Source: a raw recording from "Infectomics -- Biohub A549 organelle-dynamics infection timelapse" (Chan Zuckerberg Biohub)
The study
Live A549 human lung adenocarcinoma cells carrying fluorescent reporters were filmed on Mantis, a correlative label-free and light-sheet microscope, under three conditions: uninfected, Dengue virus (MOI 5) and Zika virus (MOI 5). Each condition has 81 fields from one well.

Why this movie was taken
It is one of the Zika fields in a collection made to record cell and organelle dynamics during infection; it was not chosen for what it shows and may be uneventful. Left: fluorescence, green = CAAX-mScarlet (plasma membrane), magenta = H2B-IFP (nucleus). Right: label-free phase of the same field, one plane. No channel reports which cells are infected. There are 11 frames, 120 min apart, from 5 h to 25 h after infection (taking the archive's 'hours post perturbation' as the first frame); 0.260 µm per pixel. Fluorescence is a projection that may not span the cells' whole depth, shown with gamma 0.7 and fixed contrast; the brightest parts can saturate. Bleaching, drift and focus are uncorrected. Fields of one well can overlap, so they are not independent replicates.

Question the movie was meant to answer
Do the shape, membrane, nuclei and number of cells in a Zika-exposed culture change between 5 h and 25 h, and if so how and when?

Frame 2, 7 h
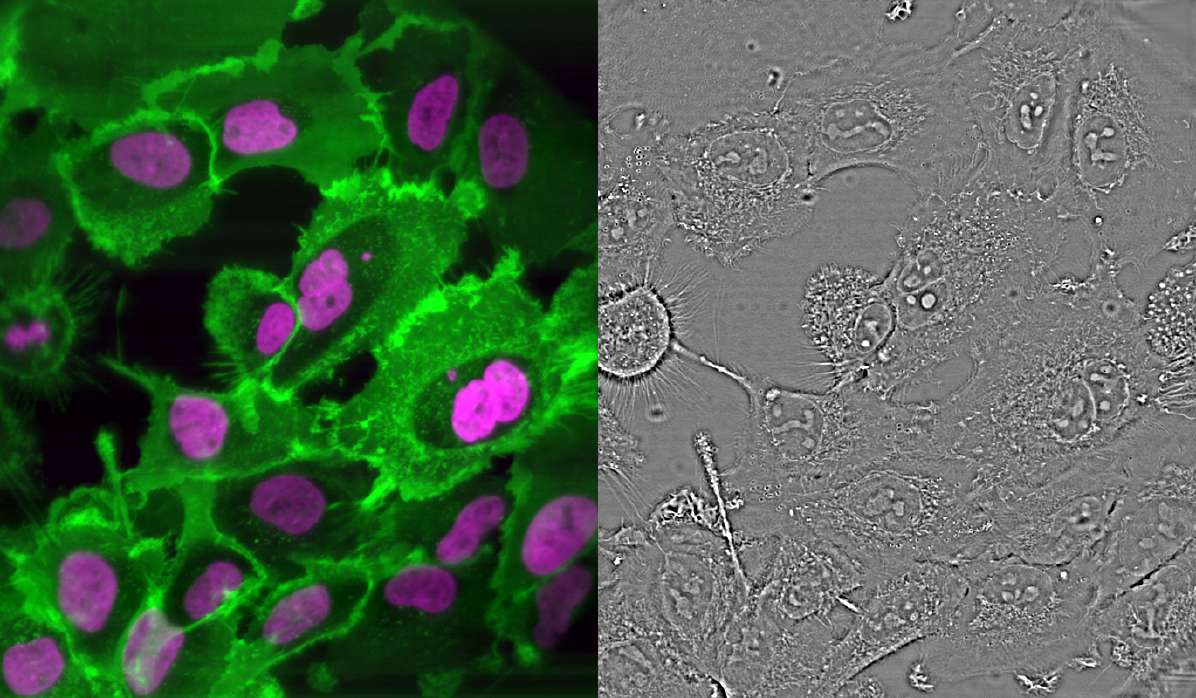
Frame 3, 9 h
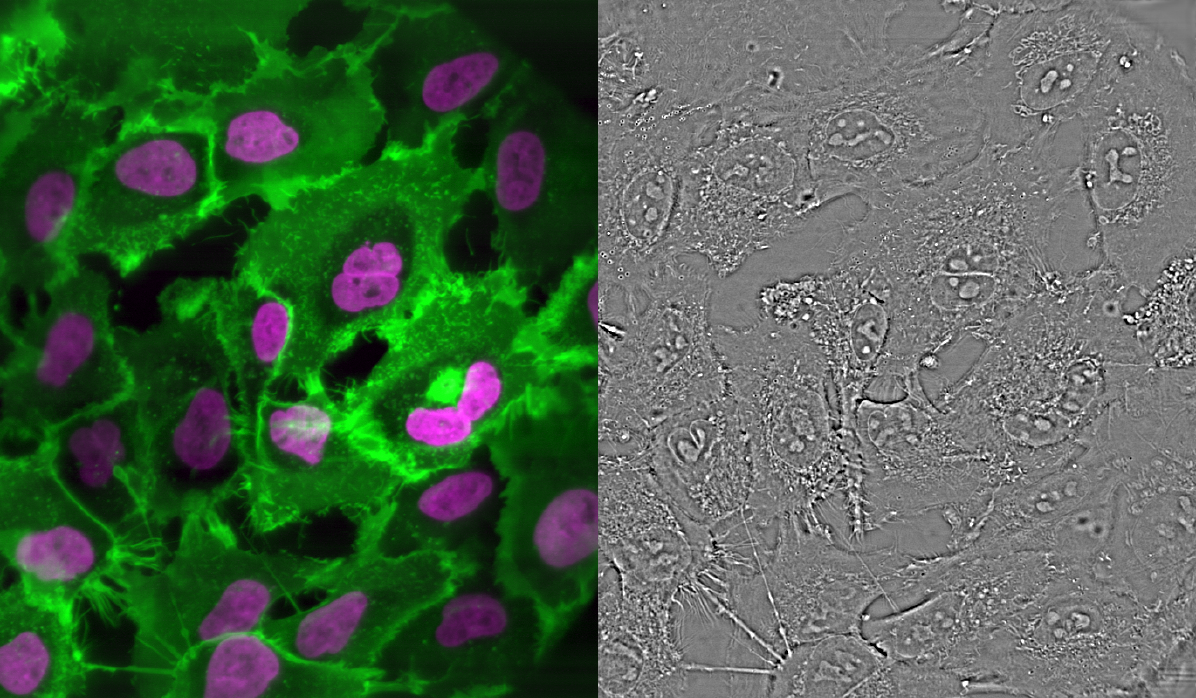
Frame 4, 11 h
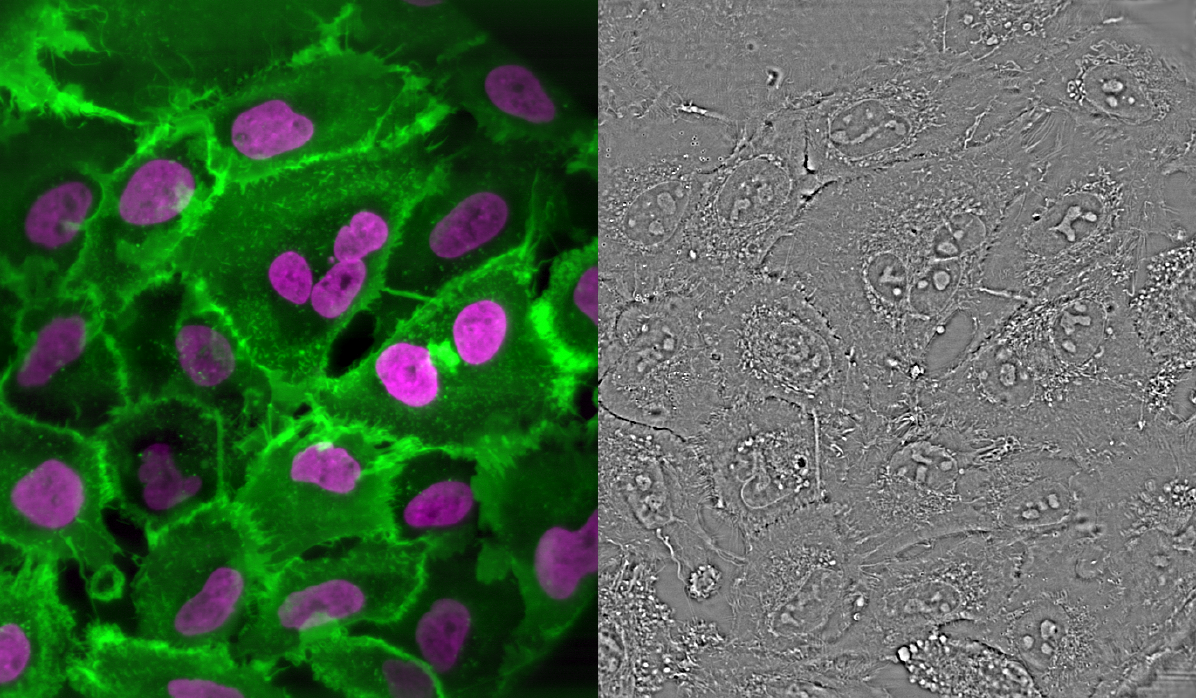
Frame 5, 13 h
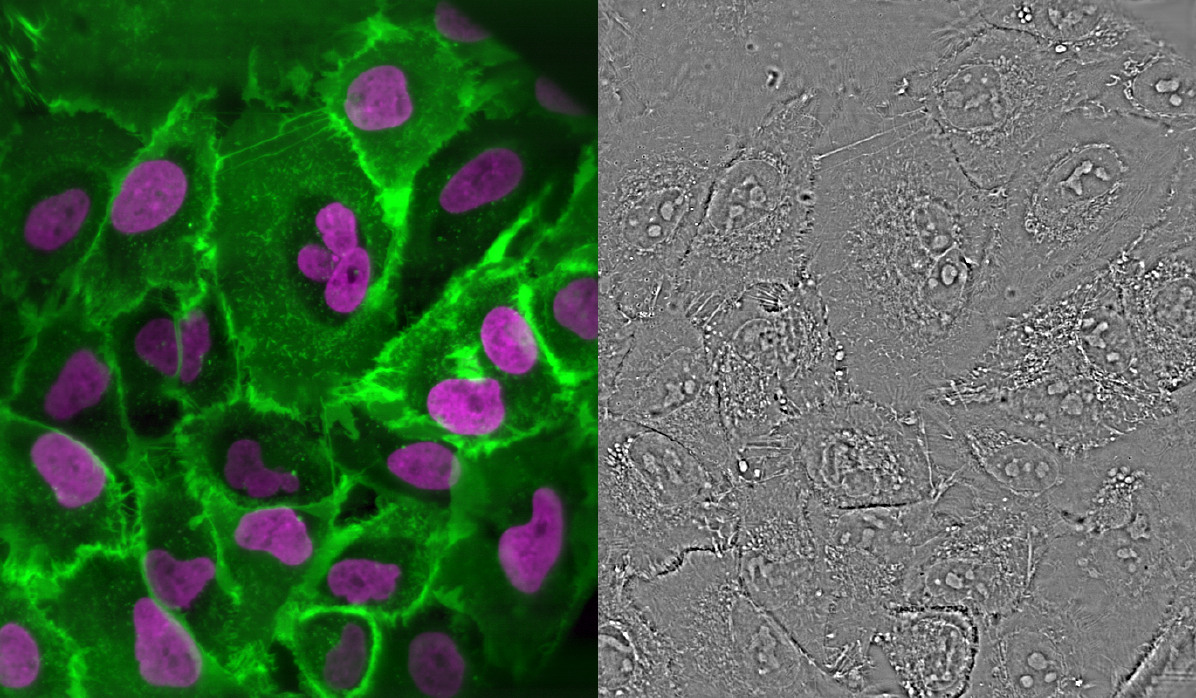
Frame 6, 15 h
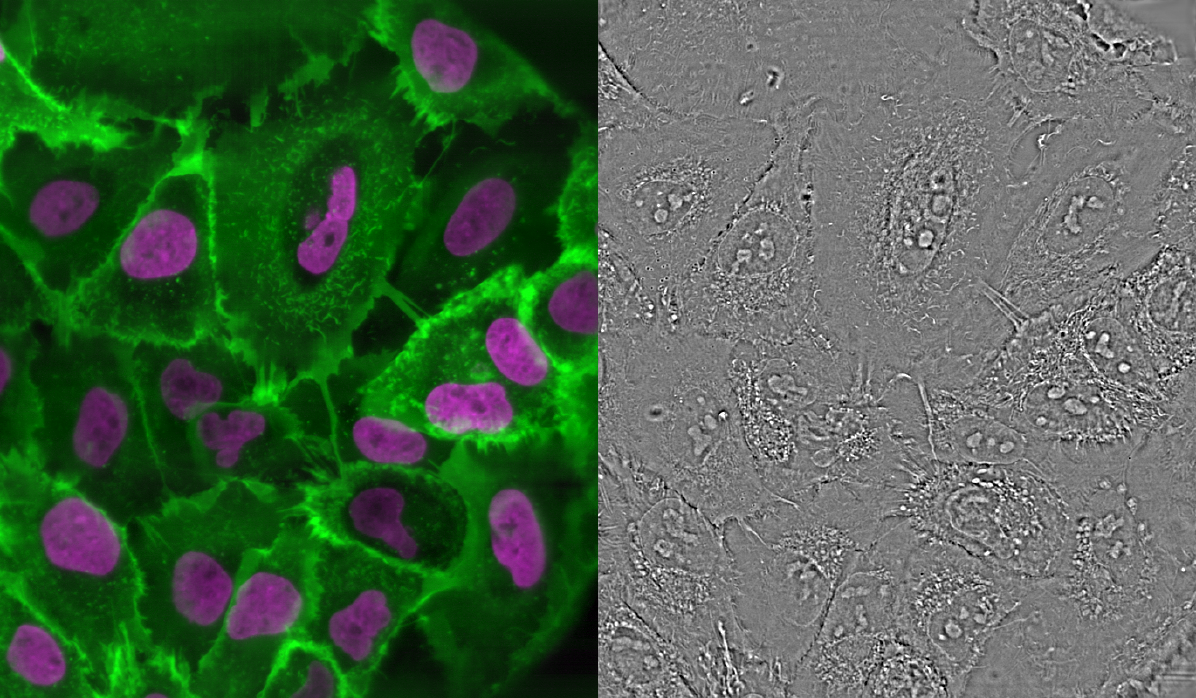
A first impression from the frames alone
A cell seems to gain its neighbour's nucleus without dividing. Seen: at 7-9 h a membrane border separates two cells; at 11 h a third nucleus lies in the large cell's membrane-dim zone and the border is gone; at 13 h the nuclei cluster together, and three lobes recur later. Inference: cell fusion or completed engulfment with loss of the inner membrane. Mature flaviviruses are not usually strong syncytium formers at neutral pH, so virus-driven fusion would be unexpected. Overlap is weakened by joint movement for many hours, but a merged cytoplasm is not shown.

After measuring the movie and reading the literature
Two neighbouring cells appear to merge into one
In one pair of cells, in one of six films examined, the membrane between two neighbouring lung cancer cells is sharp at 9 hours and no longer visible at 11 hours, after which their three nuclei sit together; merger is likely but not proven in three dimensions, and nothing ties it to Zika virus.

What cannot be tested comes first. Proof of merger needs the 3D stack or a cytoplasmic label, and proof of its origin needs frames before 5 h and an infection marker; none is available. The claim therefore rests on one pair of cells, in 1 of 6 movies viewed.

In that pair, a sharp line seen in both the membrane reporter and phase separates a small cell from a binucleate neighbour at 5, 7 and 9 h. The line is 7-11 times the nuclear-zone level. At 11 h the barrier to the third nucleus (0.06-0.11) is no higher than between the neighbour's own nuclei (0.11), while borders to surrounding cells remain at 0.28-0.32. Fading or display scaling does not explain this. The measure is imperfect: a bright internal patch gave one binucleate control a false 0.216, and ratios to the low local level are slightly above the large cell's own.

The third nucleus is very probably the neighbour's: by eye, it keeps a Y-shaped nucleolus and compact dot from 7 to 11 h, and its H2B total is steady (718, 824, 779). The pattern does not extend back to 5 h, and after 11 h the nuclei overlap and leave focus, so later continuity is less secure. The 'lobed' nucleus of the first reader is two touching nuclei with a micronucleus.

Could the projection produce it? It could hide a horizontal inner membrane, and two-hour sampling hides the act itself. It would less easily remove a vertical wall from fluorescence and phase together while sparing other walls. I put true merger at about 82% and overlap or cell-in-cell at 15%.

The cause is untested. Late re-fusion of sister cells is my single favourite (about 42%): close contact from the start, a micronucleus, similar H2B totals at 11 h and nuclei enlarging by about 60% from 5 to 9 h. Against it, no division was seen, focus inflates that growth, H2B concentration differed at 5 h, and a presumed uninfected sister pair neither matched nor enlarged. Fusion of unrelated neighbours is close behind (35%).

Both routes are known. The nearest opened paper, PMC4891019, films daughters merging 4-16 h into cytokinesis after chrysotile; PMC6721694 films rare spontaneous fusion of cancer-cell pairs. What is left as new is one example in A549. Zika is not implicated: 0 clear repeats in 5 other movies (2 Zika, 2 uninfected, 1 Dengue), one ambiguous Zika case better read otherwise, and too few fields to compare conditions. The record has no paper. Next: unprojected stacks at 9-11 h, and counts over all 81 fields per condition.

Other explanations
A) Fusion of unrelated A549 neighbours, not virus-driven, about 35%. For: no division seen; border present for at least 4 h. Against: rare at baseline in two other cancer lines (0.2-0.4%, PMC6721694).
B) Virus-driven fusion, about 5%. For: Zika-exposed well only. Against: one event, no infection marker, no clear repeat in 2 other Zika fields, acid-triggered flavivirus fusion (established knowledge; abstracts). Two uninfected fields are too few to show absence there.
C) Overlap or cell-in-cell with an inner membrane unseen in the projection, about 15%. For: one cell partly overlies the other at 5 h; no stack; third nucleus dims and leaves focus at 13-15 h. Against: CAAX and phase edges vanish together, other borders stay visible in the same frames, no rim later, nucleus does not condense.
D) Division or fragmentation of the large cell's nuclei, with the neighbour gone elsewhere, about 3%. Against: nucleolar pattern and H2B totals; but frames are 2 h apart.
E) Splice or drift: negligible; surrounding cells are continuous.

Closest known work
Nearest: PMC4891019 (opened passages). RPE-1 and LC-HK2 cells after chrysotile: about 20% of mitotic cells regress to one multinucleate cell after 4-16 h in cytokinesis; some daughters fuse after the bridge seems resolved; multipolar divisions are often followed by fusion. Same: late merging of neighbours into a multinucleate cell. Differs: fibre treatment, other lines, division filmed.
PMC6721694 (opened passages): MGC-803 and MCF-7 pairs fuse spontaneously in 0.2-0.4%, more after heat, over about 47-124 min. Differs: other lines, heat.
PMC5432067 (opened passages): cites Rengstl 2013 for re-fusion of tethered sister Hodgkin cells; original PMC3870723 unavailable.
PMC2464777 (opened passages): multinucleate HK2 lung carcinoma cells after chrysotile.
PMC6199859 (opened, no match for 'fusion'): A549 polyploid giant cells.
PMC7767094 (opened passages): viral fusion review; names dengue glycoprotein as class II.
PMC5180086 (abstract only): Zika mitotic abnormalities in neural progenitors.
Left as new: only one filmed example in A549 in a Zika-exposed well. No paper on Zika syncytia in A549 was found in these searches.

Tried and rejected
General fading as cause of border loss: rejected by same-frame neighbours. Second event in field 008000: not counted, because the cleft nucleus at 11 h probably already holds two overlapping nuclei. H2B matching as proof of sisterhood: rejected. Nuclear enlargement as proof of recent mitosis: not established; a Dengue-well pair followed a mitosis-like frame with one nucleus growing 1160 to 2300 px and the other 2558 to 2941, but an uninfected pair did not enlarge (2965 to 2339; 2854 to 2991). Segmentation of the trio from 13 h: unreliable. Merged cell area was not measured.

